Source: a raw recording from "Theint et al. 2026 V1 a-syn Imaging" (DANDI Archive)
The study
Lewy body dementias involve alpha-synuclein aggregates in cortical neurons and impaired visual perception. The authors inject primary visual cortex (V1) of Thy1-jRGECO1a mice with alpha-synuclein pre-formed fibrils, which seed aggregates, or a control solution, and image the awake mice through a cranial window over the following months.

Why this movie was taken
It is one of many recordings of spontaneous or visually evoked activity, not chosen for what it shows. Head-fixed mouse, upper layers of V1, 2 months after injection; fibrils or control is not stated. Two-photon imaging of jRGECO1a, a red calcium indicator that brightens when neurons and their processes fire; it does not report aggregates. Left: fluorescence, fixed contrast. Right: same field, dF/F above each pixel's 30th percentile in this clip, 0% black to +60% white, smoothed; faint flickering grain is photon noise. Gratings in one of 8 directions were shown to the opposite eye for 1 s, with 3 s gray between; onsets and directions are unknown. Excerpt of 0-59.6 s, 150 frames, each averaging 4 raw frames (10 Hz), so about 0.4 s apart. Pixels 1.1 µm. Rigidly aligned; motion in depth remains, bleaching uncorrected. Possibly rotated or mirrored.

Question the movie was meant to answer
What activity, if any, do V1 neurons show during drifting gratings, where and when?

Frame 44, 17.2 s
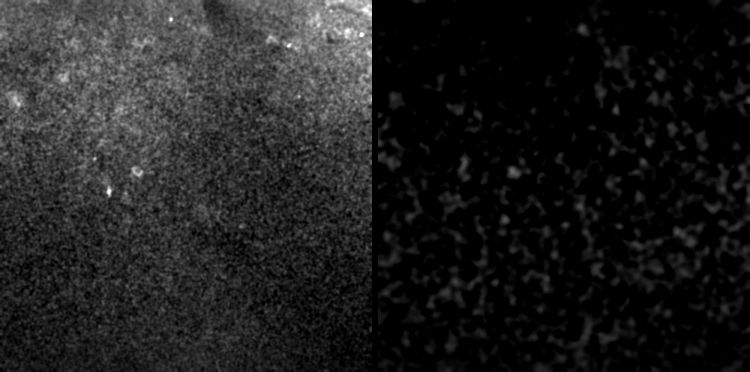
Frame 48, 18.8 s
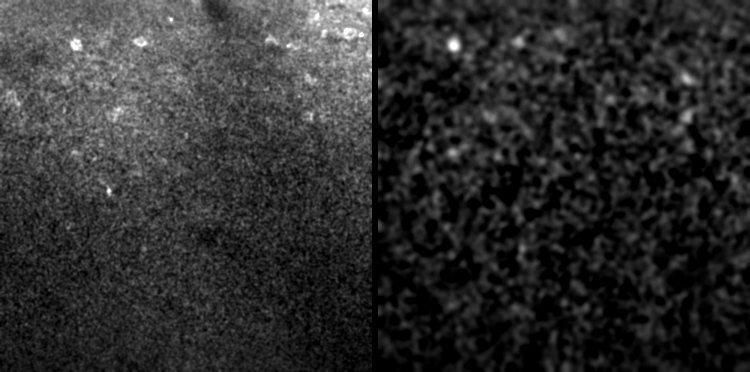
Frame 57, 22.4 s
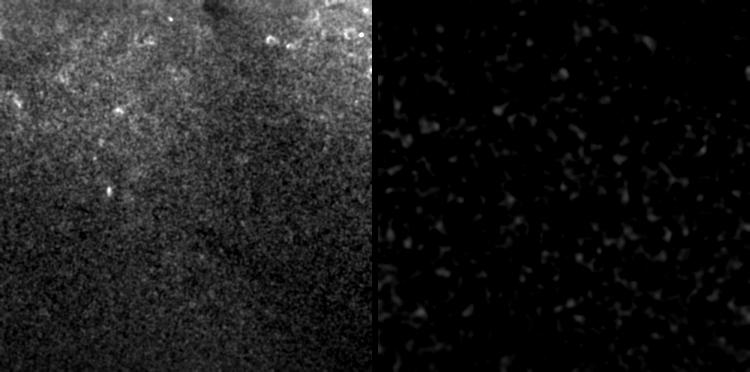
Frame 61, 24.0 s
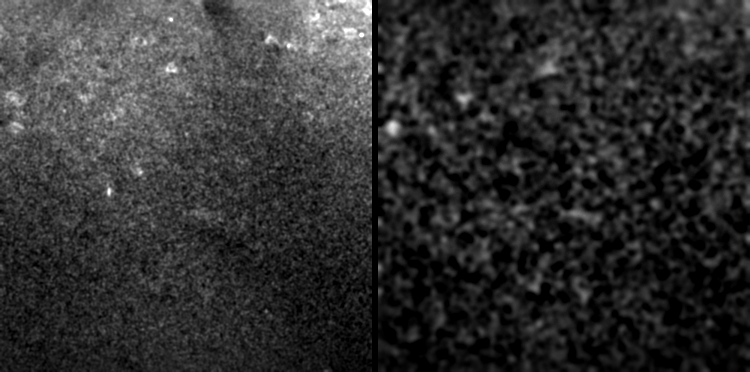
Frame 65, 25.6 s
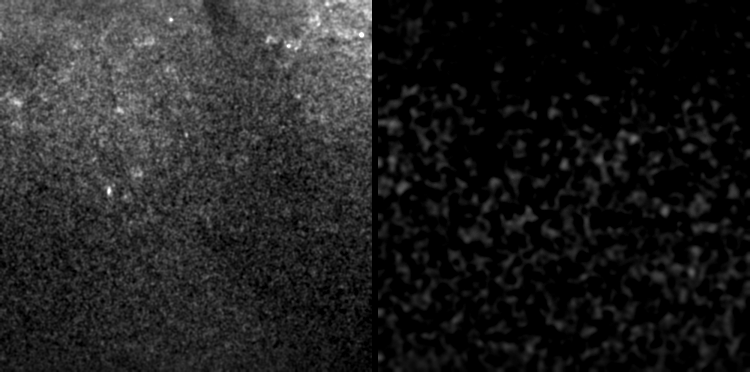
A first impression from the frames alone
The 48.8 s event looks like an amplified repeat of a weak event 32 s earlier. At 16.8 s a weak soma-sized signal accompanies the ring-shaped cell. By position it matches the middle member of the trio that is very bright at 49.2 s. A second faint spot of 16.8 s lies close to a moderate spot of 49.6 s. The ring-shaped cell goes from about 40% dF/F at 16.8 s to saturation at 49.2 s. So part of the largest shared event may be the same assembly at higher gain, with adjacent cells added, rather than a new spontaneous event. Locomotion and arousal are known to increase visual gain in mouse V1, and the poorer outline match at 49.6 s would fit movement.

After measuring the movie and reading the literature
Stronger, partly different response when a grating repeats
A strong burst of visual cortex activity at 48.8 s partly repeats a weak one 32 s earlier, probably because the same grating direction returned after eight stimuli, but 15 of its 19 responding cells were near silent the first time, so it is not simply the same group turned up.

What cannot be tested comes first: there is no stimulus log, pupil or running record, and depth motion cannot be measured in one plane. The cause of the stronger response is therefore open.

The resemblance is real. The ring-shaped cell and the middle trio cell (28% dF/F, fourth highest of 150 frames) are active at 16.8 s and again, more strongly, at 48.8-49.2 s. Frame 43 is the best match to frames 123 and 124 in 3 of 3 ROI sets, though not to frame 125 in two of them. Only 1 of 3 trio members is clearly active at 16.8 s, the ring cell also fires near 5 and 29 s, and the claimed match at 49.6 s is about 9 px off, probably another cell.

The likely reason is the stimulus. The events are 32 s apart, which is eight 4 s stimuli, and all 7 pairs of trials eight apart are positively correlated, mean 0.47 against at most 0.20 at other spacings. Allowing for the choice of phase, the lag is significant here and in 2 of 3 other gratings movies, borderline in the third (909, p 0.046, where lag 8 ranks only sixth), and absent in 2 of 2 recordings without gratings. I infer a fixed order of eight directions, so that 48.8 s is the second showing of one direction. The record does not state it, and the paper could not be opened.

The second response is not the first at one common gain. Of 19 responders, 15 were near silent at 16.8 s and reached 19-49%, one shared cell was unchanged and another fell. Common gain fails, also in a simulation that copies the selection of responders (0 of 1000), and with 10 responders found from other frames (p 0.002). However, common gain also fails in 2 of the 3 other testable pairs, so this is ordinary variability at a larger size. A state lasting two trials is possible: only this trial and the next are more variable than their partners, but just 4 of 15 added cells respond in both.

Background rose 12-17% with no gain in the contrast of reference spots, against an illumination change. But 2 of 4 reference spots lost contrast and frame 125 is distorted, so a focus change may contribute. Clipping hides the ring cell's true peak.

Shared gain and cell-specific offsets between repeats are established in V1, and gain rises with running in mice. Nothing biological is left as new, and nothing here bears on alpha-synuclein. The practical by-product is that stimulus timing can be recovered in some of these recordings.

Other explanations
- Same assembly, one uniform gain: 0.05. Ring and T2 rise together, but the fits above reject it. Cell-specific gains or a spiking threshold are not excluded: 0.4.
- Depth motion or focus contributes to the event: 0.25. For: frame 125 is the worst match, and 2 of 4 bright reference spots lose contrast at frames 123-125 (0.77, 0.76, 0.43 and 0.68, 0.79, 0.66). Against: the other 2 largely hold (0.94-1.02; 0.83-1.06), XY shift is tiny, and the fits use frames 123-124, not 125.
- Spontaneous event only, unrelated to the grating: 0.05. Against: lag-8 match and shared cells beyond the ring. A spontaneous or behavioural part added to an evoked response: 0.4.
- Illumination change: 0.03. Background rises 12-17% but no reference spot's contrast does (0.66-0.99).
- Chance match of the two frames: 0.05.

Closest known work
- PMC4534383 (opened, passages), nearest: V1 variability across repeats explained by shared multiplicative gain plus cell-specific additive offsets. Same: repeats differ by shared factors. Differs: many trials and a formal model; here one pair, where uniform gain plus a common offset fails but cell-specific offsets would fit. Nothing is left as new biologically.
- PMC11575896 (opened, passages): shared gain in mouse V1 rises with running. Differs: behaviour measured there.
- PMC10956720 (opened, passages): trial-specific, spatially correlated deviations in awake mouse V1 by two-photon imaging.
- PMC8376248 (abstract only): ensembles recur in spontaneous and evoked V1 activity.
- PMC8643497 (opened, word search): cortical alpha-synuclein dysfunction; nothing on repeated gratings found.

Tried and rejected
- My first lag-8 p-values chose the best phase; rerun with that choice in the null. Mouse 909 no longer counts as a clear repeat: in the first analysis its lag 8 was 0.24 against 0.22 at lag 1.
- Common-gain rejection as special to this event: dropped, since pairs 5-13 and 6-14 also fail.
- A sustained state carrying most added cells: weakened to 4 of 15.
- A lasting gain rise in all later trials: pairs other than 4-12 and 5-13 have spread ratios 0.82-1.52.
- Motion as a gain predictor: XY shifts are too small to use.
- Display and processing: the clip is an excerpt, with 4-frame averaging, 1 px smoothing and a 30th-percentile baseline in the right panel. I used the left panel with local background. These steps cannot create a spot at one cell in one frame or a 32 s lag seen only with gratings. They can hide weak or brief responses at 16.8 s, blur timing to 0.4 s, and clip bright cells; the excerpt leaves only 7 repeat pairs. Single-plane imaging can change which cells are seen.

